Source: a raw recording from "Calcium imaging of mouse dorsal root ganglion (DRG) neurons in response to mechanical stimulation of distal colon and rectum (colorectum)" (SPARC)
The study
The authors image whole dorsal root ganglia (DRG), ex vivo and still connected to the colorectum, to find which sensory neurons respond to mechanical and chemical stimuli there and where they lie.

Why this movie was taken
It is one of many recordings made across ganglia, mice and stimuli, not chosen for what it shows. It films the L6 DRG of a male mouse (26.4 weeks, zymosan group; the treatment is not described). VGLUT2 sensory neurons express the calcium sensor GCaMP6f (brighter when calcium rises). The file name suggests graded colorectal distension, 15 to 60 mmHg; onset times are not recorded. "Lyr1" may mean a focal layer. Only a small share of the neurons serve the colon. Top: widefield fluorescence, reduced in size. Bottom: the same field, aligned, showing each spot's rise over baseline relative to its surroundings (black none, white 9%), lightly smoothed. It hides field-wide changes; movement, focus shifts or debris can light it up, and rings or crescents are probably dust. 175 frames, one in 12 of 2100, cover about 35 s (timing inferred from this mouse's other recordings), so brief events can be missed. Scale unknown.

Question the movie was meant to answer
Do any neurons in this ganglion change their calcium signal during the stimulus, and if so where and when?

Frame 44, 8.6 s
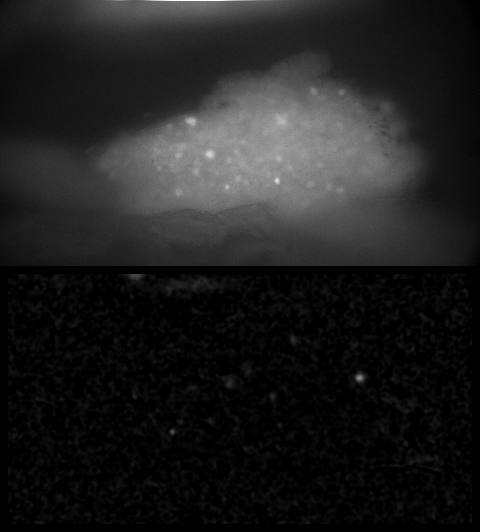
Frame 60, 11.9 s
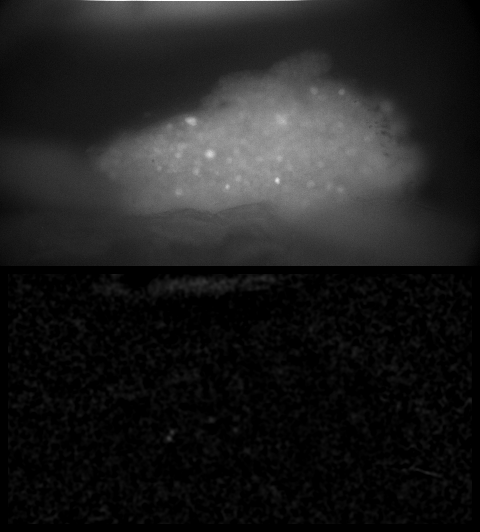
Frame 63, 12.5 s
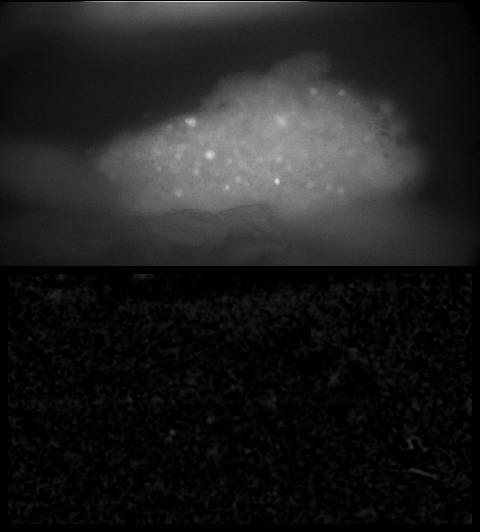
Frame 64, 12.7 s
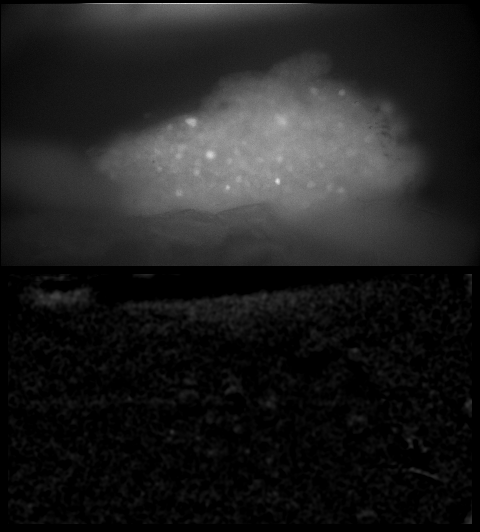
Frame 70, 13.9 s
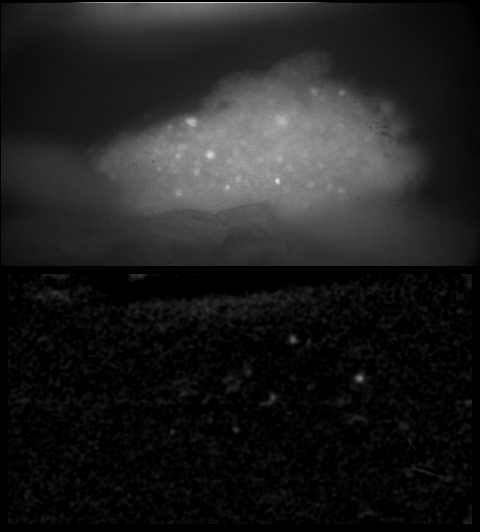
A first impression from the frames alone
Several faint spots recur at fixed positions during the active phases, so the responding group is probably larger than three cells. Seen: a weak spot on the tapered side of and below the blunt-end soma is present at 10.9, 14.9-16.9, 19.7, 23.9 and 28.0 s. A broad patch between the pair and the blunt-end soma appears at 15.9-16.9, 20.9-23.9 and 30.0-30.6 s. A small spot just below the pair appears at 6.8, 19.7-20.9 and 25.9-28.0 s. A broad upper-central patch appears at 7.8-8.9, 13.9-15.9, 20.9-23.9 and 30.0 s. All are missing or doubtful in the gaps. The notes treated some of them as scattered light or displaced edges. Inference: return to the same place in several phases, including moments with few arcs (14.9, 23.9 s), suggests somata that are deeper or weakly driven; the broad shape of some fits out-of-focus cells. Residual motion that repeats with each step could imitate this.

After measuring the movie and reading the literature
More gut-sensing neurons respond than first appear
Nine very faint spots brighten each time the mouse bowel is probably stretched, and six of them that stand clear of the brightest cell come back in a recording focused at another depth, so they are most likely extra responding nerve cells.

First, what could not be tested or went against the reading. No pressure trace and no unstimulated or non-colonic recording were available, so "driven by colon stretch" is inferred. Layer and trial are confounded. After strict regression on movement and focus only five of nine faint spots stand out (four over frames 1-128), though an accepted bright cell also fails that test. Two of the nine do not repeat.

Three somata recur plainly in this L6 ganglion: one at the blunt end and a pair above it. The first reader suspected that faint patches around them were further cells. For at least six patches this is very probably right.

Movement was the main worry. The deposited film is already registered, so its blank borders record the true shift. Comparing active and quiet frames only at equal shift removes the dust arcs but leaves nine of nine faint spots, at z 5 to 11. In the fourth phase dust rises as much as the spots, so I gave it no weight. A mild focus change affects bright resting cells from phase 3, but not phases 1 and 2, when most of the spots are already active.

The independent test was other recordings of the same ganglion. Seven of nine spots repeat at the same place in a distension trial at another focal layer, where chance predicts 0.4. One of the seven, the flank of the blunt soma, may be that soma's glare, leaving six. Four narrow in Lyr2 without losing amplitude, one from 9.7 to 6.5 pixels; the spot below the pair does the reverse and is strongest in Lyr0; the upper-central spot repeats without narrowing. The trials are not simultaneous views. In shear flow, four, one and none of nine pass in three movies.

One spot below-left of the blunt soma also has its own timing: silent early in phase 1 in both trials where it is visible. Other differences in timing did not repeat, and I dropped them.

Could processing have made this? Traces come from the reduced, compressed top panel, one frame in 12, averaged over phases and 5x5 pixels. Averaging is needed to see 0.5-2% changes, and brief events are lost, but it does not explain repeats at fixed places in separate files. Spot positions were picked from a mean map, which is why the repeats matter.

So the recurring group is at least nine cells (three plus six), not three. This is expected: PMC6513768 recorded at several planes and reports 20-80 colorectal neurons per ganglion. What is new is only the count and positions here.

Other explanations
Residual motion or dust (about 4% for the six repeated spots). Against: equal-shift comparisons remove the arcs but not the spots. For: it does explain frames 128-153, and blind correlation maps of the three distension movies give about as many negative as positive peaks, so step-locked artefacts exist and a blind count is not reliable. Two spots sit on strong resting gradients, flank (87th percentile) and (308,121) (85th); the other repeated spots do not (26th-68th).

Focus shift with each step (about 3%). Static somata drift in P3-P4, some with opposite sign in Lyr0, but stay near 0 in P1-P2, when most of the faint spots are already on.

Light scattered from the blunt soma (about 3% overall; about 40% for the flank). Against: (341,133) has its own onset and is absent in Lyr0 (z-0.9) while the blunt soma is bright there (z26.5). The flank has no clearly independent time course in Lyr1.

In-plane but weakly responding somata: fits (248,103), whose width does not change; still extra cells.

Glia or neurite signal: not excluded by the images. Expression is VGLUT2-driven, and the sharpest widths (5.7-7.7 px) are close to the accepted pair (5.5-6.5 px).

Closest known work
Nearest: PMC6513768 (opened at passages). Same preparation, L6 DRG, GCaMP6f, graded distension and shear; focal planes 50 um apart; signals captured 40-70 um below the surface; 20-80 colorectal neurons recorded per DRG. Same: many responders at several depths. Differs: does not treat faint out-of-focus responders or this animal.

PMC7991386 (opened): same set-up, two focal planes to capture more cells. Differs: other mice.

PMC5962542 (abstract only): out-of-focus background in widefield imaging; not DRG.

Left as new: only the positions and count in this one ganglion.

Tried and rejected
Blind count of pixels correlated with the blunt soma: positive >0.5 vs negative 13 vs 15 (Lyr1), 20 vs 14 (Lyr0), 17 vs 21 (Lyr2); rejected. Phase 4 as evidence: rejected. (221,98) and (272,130): own timing, not group members. Simultaneous recording of Lyr0_2d and Lyr2_2d: rejected. Transient kinetics of (308,121) as a general trait: dropped, not repeated. First registration script failed on a library argument; a check was empty. Added for this version: the equal-shift on/off test in six movies with null positions.

